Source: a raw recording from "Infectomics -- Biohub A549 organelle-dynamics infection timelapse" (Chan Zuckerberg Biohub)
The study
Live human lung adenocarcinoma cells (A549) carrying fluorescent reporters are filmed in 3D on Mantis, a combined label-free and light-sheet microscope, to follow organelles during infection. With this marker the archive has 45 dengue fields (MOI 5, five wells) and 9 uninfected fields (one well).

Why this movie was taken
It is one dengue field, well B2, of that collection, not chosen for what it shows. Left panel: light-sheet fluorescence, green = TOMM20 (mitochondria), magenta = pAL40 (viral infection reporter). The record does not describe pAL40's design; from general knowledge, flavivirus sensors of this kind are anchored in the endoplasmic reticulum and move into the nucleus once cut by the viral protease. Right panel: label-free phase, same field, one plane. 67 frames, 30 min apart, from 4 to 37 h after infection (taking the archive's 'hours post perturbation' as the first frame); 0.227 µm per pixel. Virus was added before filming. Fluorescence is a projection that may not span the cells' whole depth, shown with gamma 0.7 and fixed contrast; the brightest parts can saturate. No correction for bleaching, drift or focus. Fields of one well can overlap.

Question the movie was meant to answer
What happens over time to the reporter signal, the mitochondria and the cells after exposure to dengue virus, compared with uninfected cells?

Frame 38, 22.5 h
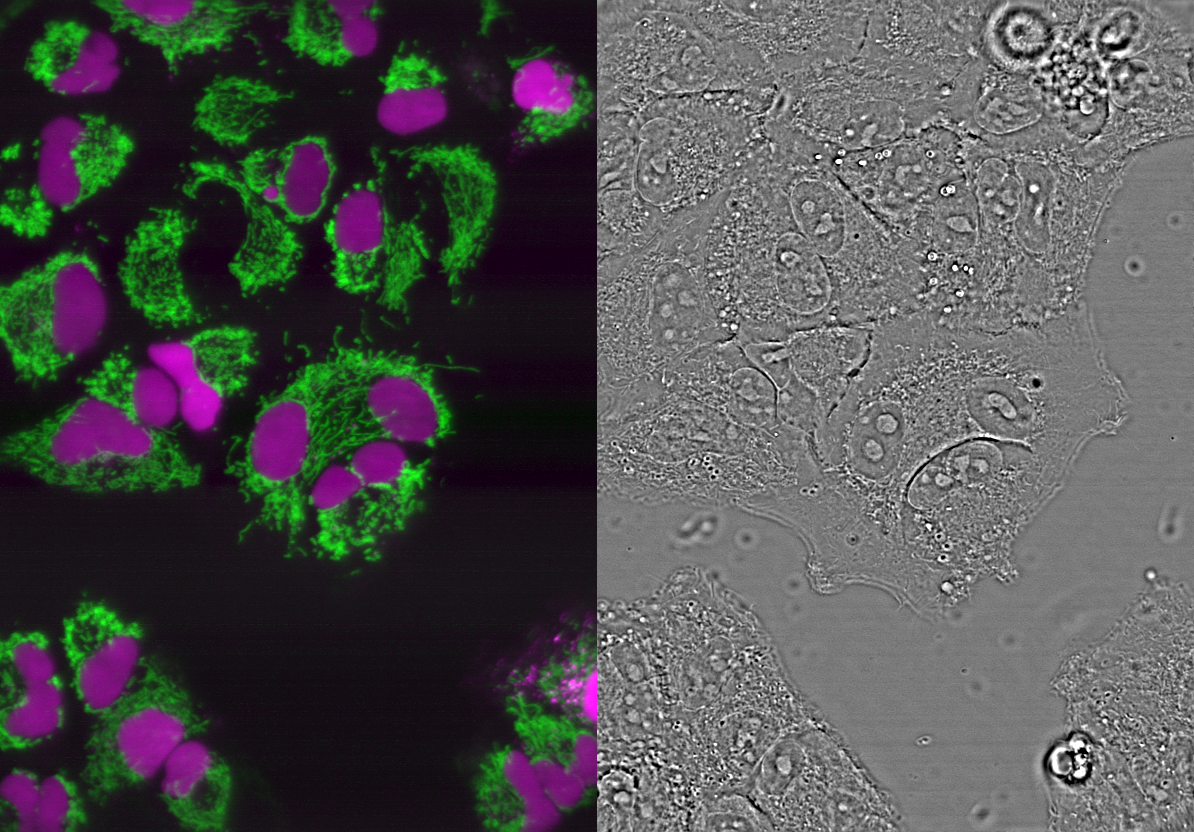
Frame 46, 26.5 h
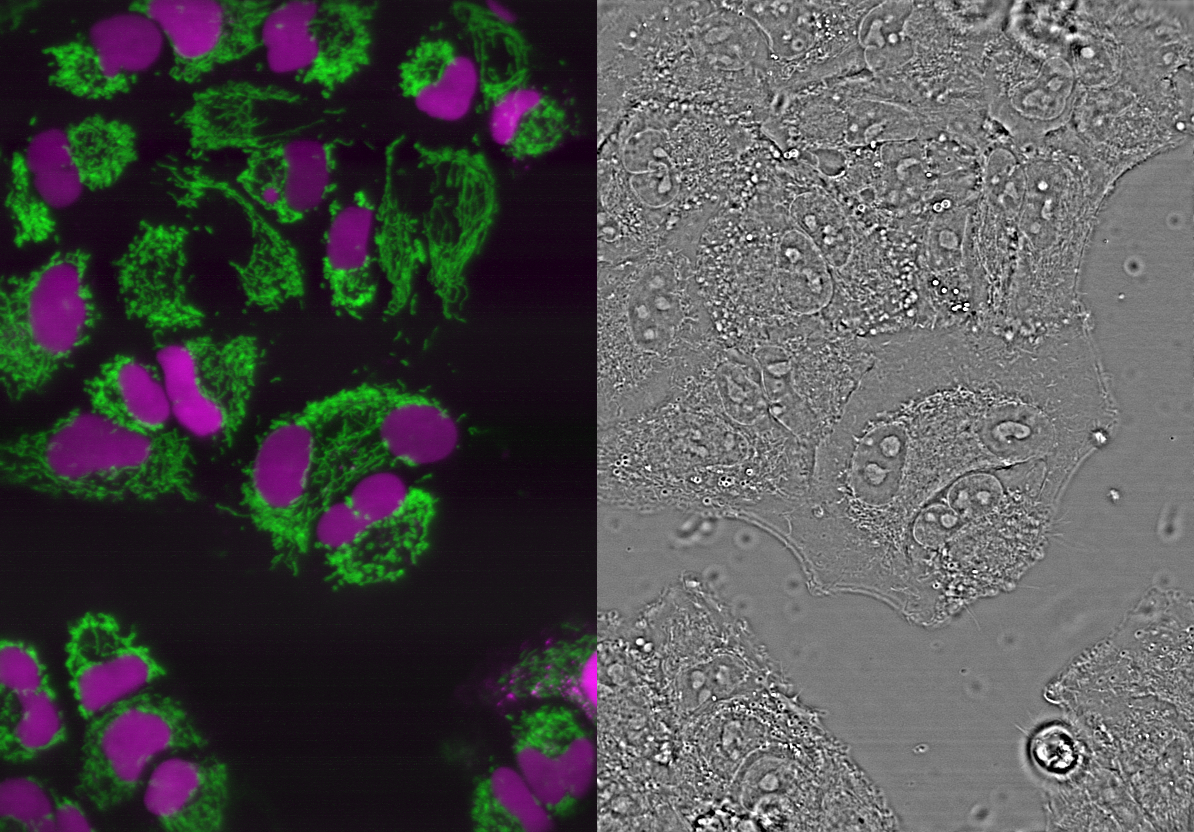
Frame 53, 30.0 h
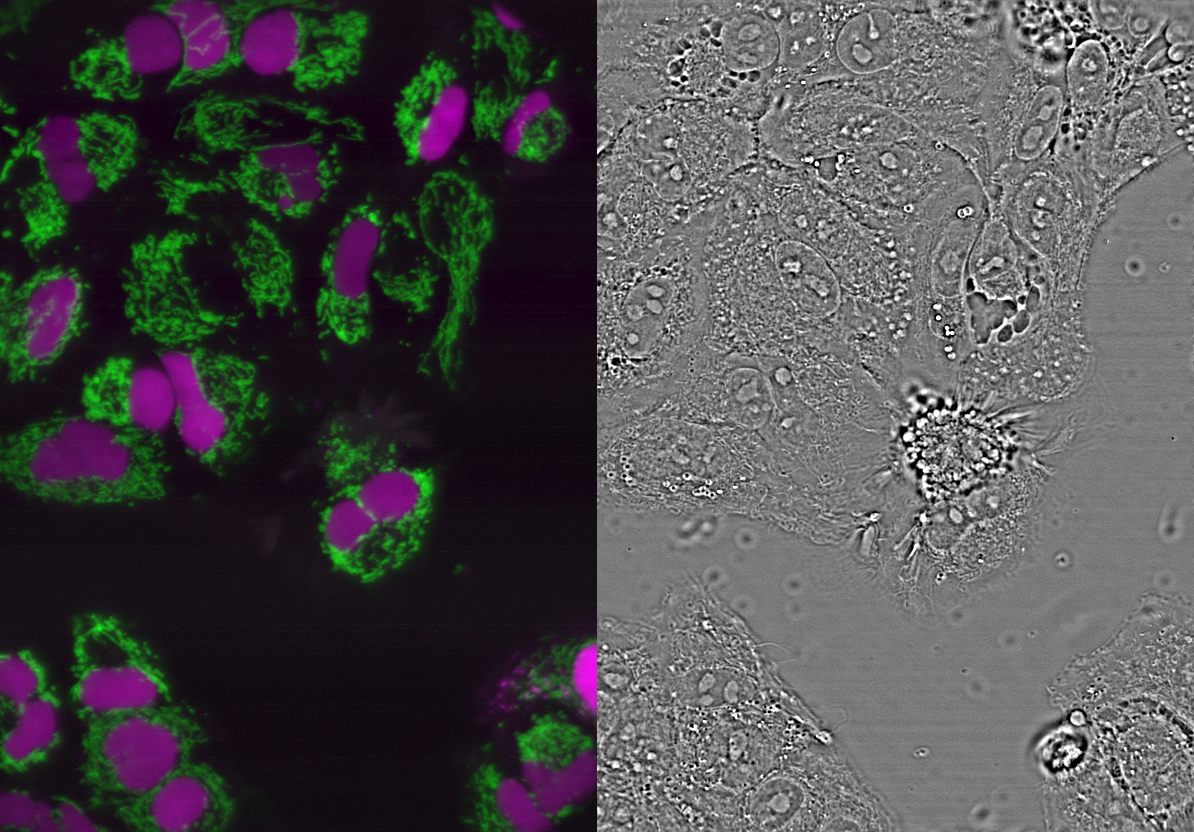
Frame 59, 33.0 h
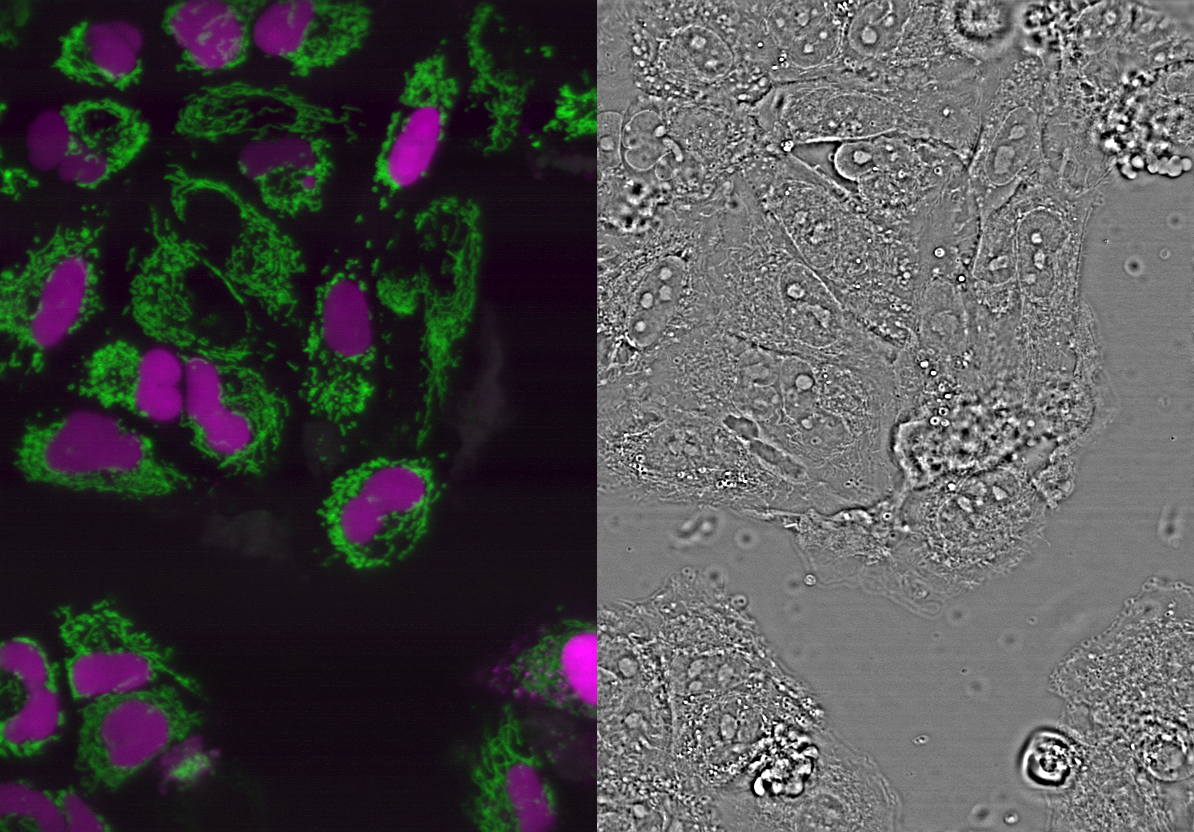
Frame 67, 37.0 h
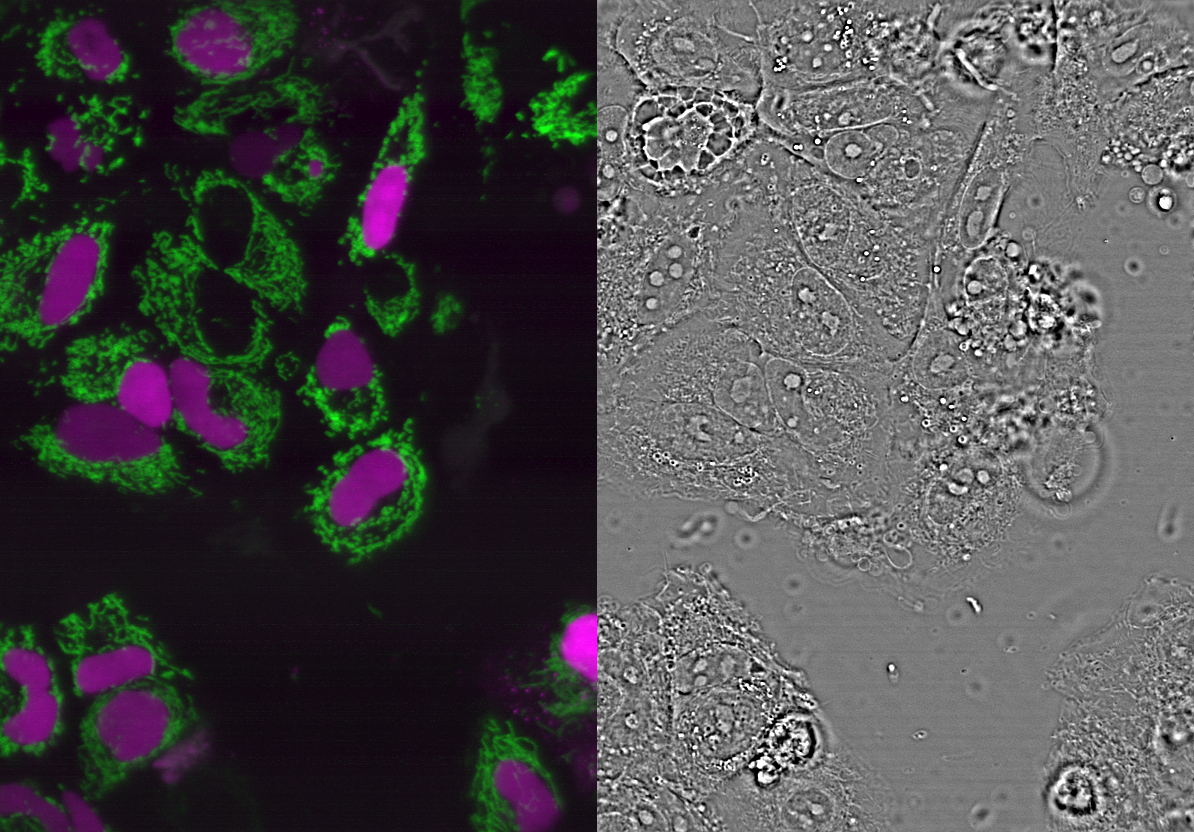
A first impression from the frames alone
Vacuolation starts almost together in separate cells, with or without reporter, and is reversible in some. Seen: after a quiet phase without vacuoles, the binucleate cell and a reporter-poor neighbour both vacuolate at about 27 h. By 27.5 h a cell near the upper-right dead remains looks vacuolated too. More cells follow by 29.5-30 h and others from 34.5 h. Some clear within hours and others die. Inference: such a sharp onset in cells with very different reporter levels suggests a shared trigger, such as a common infection clock, a factor released by dying cells, or a change in medium. Vacuolation in a reporter-poor cell also suggests it is either infected but unreported or a bystander. Paraptosis-like ER vacuolation is known for Zika, but a recovery branch is less expected.

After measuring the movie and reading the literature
Dengue-infected cells swell with vacuoles, some clear
About a day after dengue virus was added, some lung cells in all four infected fields examined filled with fluid-looking vacuoles, and at least four of about 30 cleared them within hours, while no such cells were seen in two uninfected fields.

What cannot be settled comes first: no marker identifies the vacuoles, no stain shows which cells are infected, and my automated comparison of vacuoles with reporter state was inconsistent.

What is seen is clear. At 27 h, small dark compartments appear in three cells of this field: a binucleate cell, an elongated neighbour and a cell at the upper-right edge. Within an hour or so they are large polygonal vacuoles that push mitochondria aside. More cells follow until the end. The same happens in all three other dengue wells opened, so 4 of 4 dengue fields, and in 0 of 2 uninfected fields, both from one well. A noisy detector, which also counts granules and debris, rises late in every dengue field and stays flat in controls.

Fates differ. Of about 30 scored cells, 4 were seen to clear. An upper-left B2 cell with nuclear reporter clears within about 3 h and is intact at 37 h. An A4 cell without reporter was intact after clearing. Another A4 cell died after clearing, and the B2 neighbour's pair blebs at 36.5-37 h. Clearing is thus sometimes only a reprieve. Phase is a single plane, so vacuoles leaving focus could mimic clearing, though nuclei stay sharp in the B2 cells.

The shared-trigger inference fares less well. Onsets run from 23 to 36 h, and coincidences within a field match shuffled data (16 pairs, expected 16.0, p=0.50). The test is weak, being based on by-eye onsets; a loose common infection clock remains possible.

The reporter-poor neighbour is at cell-free level in nucleus and cytoplasm. The projection may not span the cell's depth, but its mitochondria are imaged. It probably does not express the sensor, so its infection cannot be read; 4 vacuolating cells are of this kind. By eye, 0 of about 21 cells keeping the sensor in the cytoplasm showed vacuoles in the overlay frames. This argues against a factor acting on every cell, but about 15 of them form one area of A4, and the automated B3 figure went the other way.

The best reading is infection-linked vacuolation resembling that of Zika, described as ER-derived and paraptosis-like in the nearest paper I opened. Dengue-exposed monocytes also vacuolate, and BK polyomavirus vacuoles can reverse. What may be new is only the clearing in dengue-exposed A549 cells, in four cells; the key Zika paper was not readable. Needed: ER-lumen and endocytic markers, viral antigen at endpoint, and per-cell fates over all 45 dengue and 9 control fields.

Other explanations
1. Factor from dying cells acting on bystanders (about 15%). For: 3 B2 cells and 3 neighbouring A4 cells start together; known for BK polyomavirus; B3 automated density was higher in cytoplasmic-reporter areas (22.7 v 14.1). Against: 0 of about 21 cytoplasmic-reporter cells by eye; coincidence at chance, a weak test.
2. Medium, temperature or imaging stress (about 5%). For: many onsets at 28-30 h. Against: 0 of 2 control fields; onsets spread over 13 h. Controls are one well and received no vehicle.
3. Endosomal or macropinocytic vacuoles rather than ER (about 30% as an identity question; compatible with the main explanation). For: fluid-like, merging, clearing in hours. No marker; cannot tell.
4. The 4 reporter-less vacuolating cells are true bystanders (about 15%). For: no nuclear reporter. Against: no cytoplasmic reporter either, so they probably do not express it.
5. Imaging artefact. For vacuoles, under 2%: they have walls, grow and displace mitochondria while nearby cells are clean. For apparent clearing, about 10%: phase is one plane, and vacuoles could leave it. Nuclei and nucleoli of the cleared B2 cells stay in focus.

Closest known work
Nearest opened: PMC6971992 (passages read), review of Zika and the ER. Citing Monel 2017, it reports time-lapse and electron microscopy of extensive ER-derived vacuoles ending in paraptosis-like death. Same morphology; different virus; passages read do not mention recovery. Left as new, if anything: clearing in 4 cells, in dengue-exposed A549.
PMC5470047 (Monel 2017; tried, not in the open collection): probably the closest primary paper; whether it covers dengue or recovery is unchecked.
PMC7508361 (passages read): Zika vacuolation in myoblasts. PMC9555206 (passages read): Zika vacuoles in neural progenitors, reduced by heparin. Same kind; other virus and cells.
PMC8121593 (passages read): dengue exposure vacuolates blood monocytes, associated with TNF-alpha. Same virus; other cells, no single-cell course.
PMC11581322 (passages read): BK polyomavirus, transient endo-lysosomal vacuoles and a later wave beside lysed cells. Same reversibility; different virus.
PMC9640912 (passages read): dengue ER-anchored reporter, relocation from about 8 h, ER expansion. Same sensor principle; no vacuole passage returned.

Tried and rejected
First detector: background too high; replaced, still counting granules and debris. Automated vacuole density, cytoplasmic-reporter versus other cytoplasm: B3 22.7 v 14.1 (against my reading), B4 10.9 v 25.8 (for), A4 11.3 v 13.9 (weak), per 100,000 px; the masks catch halos and false positives, so undecided. Back-tracking for a relocation-to-vacuole lag: tracks merged or jumped and binucleate start points were wrong; no lag claimed. A check boxes misplaced; redone in a check. The onset permutation uses onsets read by eye from sheets with gaps of up to several frames, so it is weak. Zoomed checks of spared and reporter-less cells could not be displayed. A3 not opened (much phase missing). Monel 2017 could not be read.

